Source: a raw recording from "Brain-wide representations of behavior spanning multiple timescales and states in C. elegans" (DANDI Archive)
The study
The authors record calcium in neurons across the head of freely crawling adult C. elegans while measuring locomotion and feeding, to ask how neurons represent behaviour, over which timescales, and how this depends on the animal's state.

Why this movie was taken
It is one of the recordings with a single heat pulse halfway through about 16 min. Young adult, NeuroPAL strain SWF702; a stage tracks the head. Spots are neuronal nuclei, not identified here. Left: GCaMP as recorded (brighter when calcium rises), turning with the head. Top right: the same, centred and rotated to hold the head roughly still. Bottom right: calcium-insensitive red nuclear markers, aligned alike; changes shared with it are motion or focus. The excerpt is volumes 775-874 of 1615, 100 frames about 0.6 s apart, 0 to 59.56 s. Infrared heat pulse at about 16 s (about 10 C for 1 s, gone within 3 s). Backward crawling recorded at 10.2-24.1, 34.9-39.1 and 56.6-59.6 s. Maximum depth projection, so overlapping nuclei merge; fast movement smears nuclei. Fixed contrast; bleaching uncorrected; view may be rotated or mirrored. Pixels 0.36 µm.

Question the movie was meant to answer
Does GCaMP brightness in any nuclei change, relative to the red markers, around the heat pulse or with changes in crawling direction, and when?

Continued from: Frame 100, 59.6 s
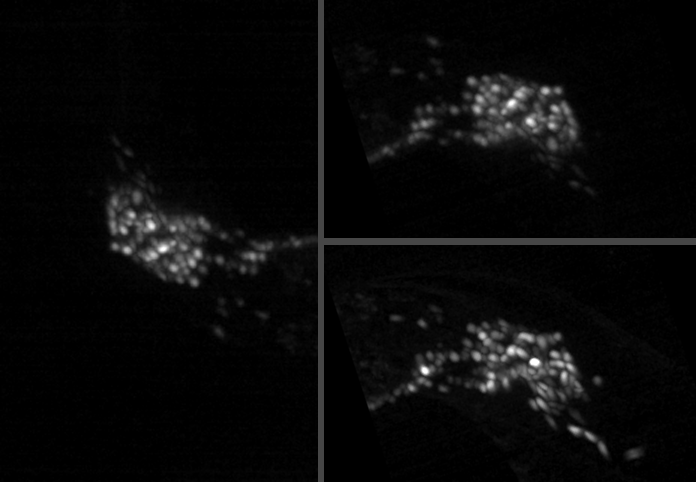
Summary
The worm's head circuit alternates between two states, with forward-associated neurons falling as reversal-associated ones rise. Two adjacent rear nuclei with weak red marker keep high GCaMP signal through forward bends of both directions, then fade at 10.2-11.4 s as backing begins. A front nucleus just behind the nerve ring fades over the first 4 s, climbs from about 10.8 s, leads by 11.4 s and reaches the top of the display range by 13.2 s, before the heat pulse. Middle and rear spots follow from about 14 s. After the pulse the worm keeps backing without speeding up. Reversal ends at 24.1 s in a bend toward the string side; the forward pair recovers at 28.3-29.5 s while the front spot drains slowly to about 34 s. Around the second reversal (34.9-39.1 s) the pair falls, the front spot leads by 36.1 s, middle and rear spots peak at 39.7-40.3 s, and the pair returns at 41.5-42.7 s. The pair falls again from 54.7 s, around the third reversal. AVB/RIB and AVA/AVE/RIM are plausible identities from other work, but no cell was identified here.

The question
Largely answered for direction, only partly for heat. The rear pair falls around all three reversals (10.2-11.4, 34.9-37.3 and 54.7-57.2 s) and recovers after the first two. The front spot rises in all three (10.8-13.2, 34.9-37.9 and 57.2-59.6 s) while the strong red marker beneath it shows no matching rise. A red-poor cell just ahead of the nerve ring also rises around each, and another anterior cell flares for 1-2 s near each start. With heat, GCaMP dims across the head by about 12 per cent relative to red at 16.8 s; the same dip occurs in four other heated worms but not in an unheated one, so it probably reports warm sensor. One cell touching the front spot, with weak red marker, becomes distinct at 17.4 s, stays bright to about 25 s and does not light up in the second reversal. It is the best candidate for a heat response, but the first reversal was also three times longer. A neighbour of the middle spot is bright only at 17.4-18.0 s, during a head roll. Cell matching is by position and red brightness, and the brightest values are clipped.

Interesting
1. A posterior cell, away from the string and with almost no red marker, jumps about eightfold at 22.3-22.9 s, is falling by 25.3 s and at a third of its peak by 27.1 s. It may be the head mesodermal cell, which fires about every 50 s in the defecation cycle (PMC10349088); its faster decay here is a reason for doubt. A similar flash in an unheated worm argues that heat is not needed. Check it against defecation contractions.

2. Before the third recorded reversal the forward pair falls and the cell ahead of the nerve ring rises, by about 1 s and several seconds. Waning forward drive might permit backing. Confidence is low: it is one case, and head roll and onset scoring affect timing. Align tracked, red-normalised traces to many reversals, then silence the cells optogenetically.

3. The front spot stays near its peak about 4 s after both completed reversals, while the worm bends toward the string side both times. It may carry reversal activity into the turn, or reflect slow nuclear GCaMP decay. Its fall over the first 4 s suggests an earlier reversal before the excerpt. Compare with voltage or faster cytoplasmic calcium imaging, and with reversals lacking turns.

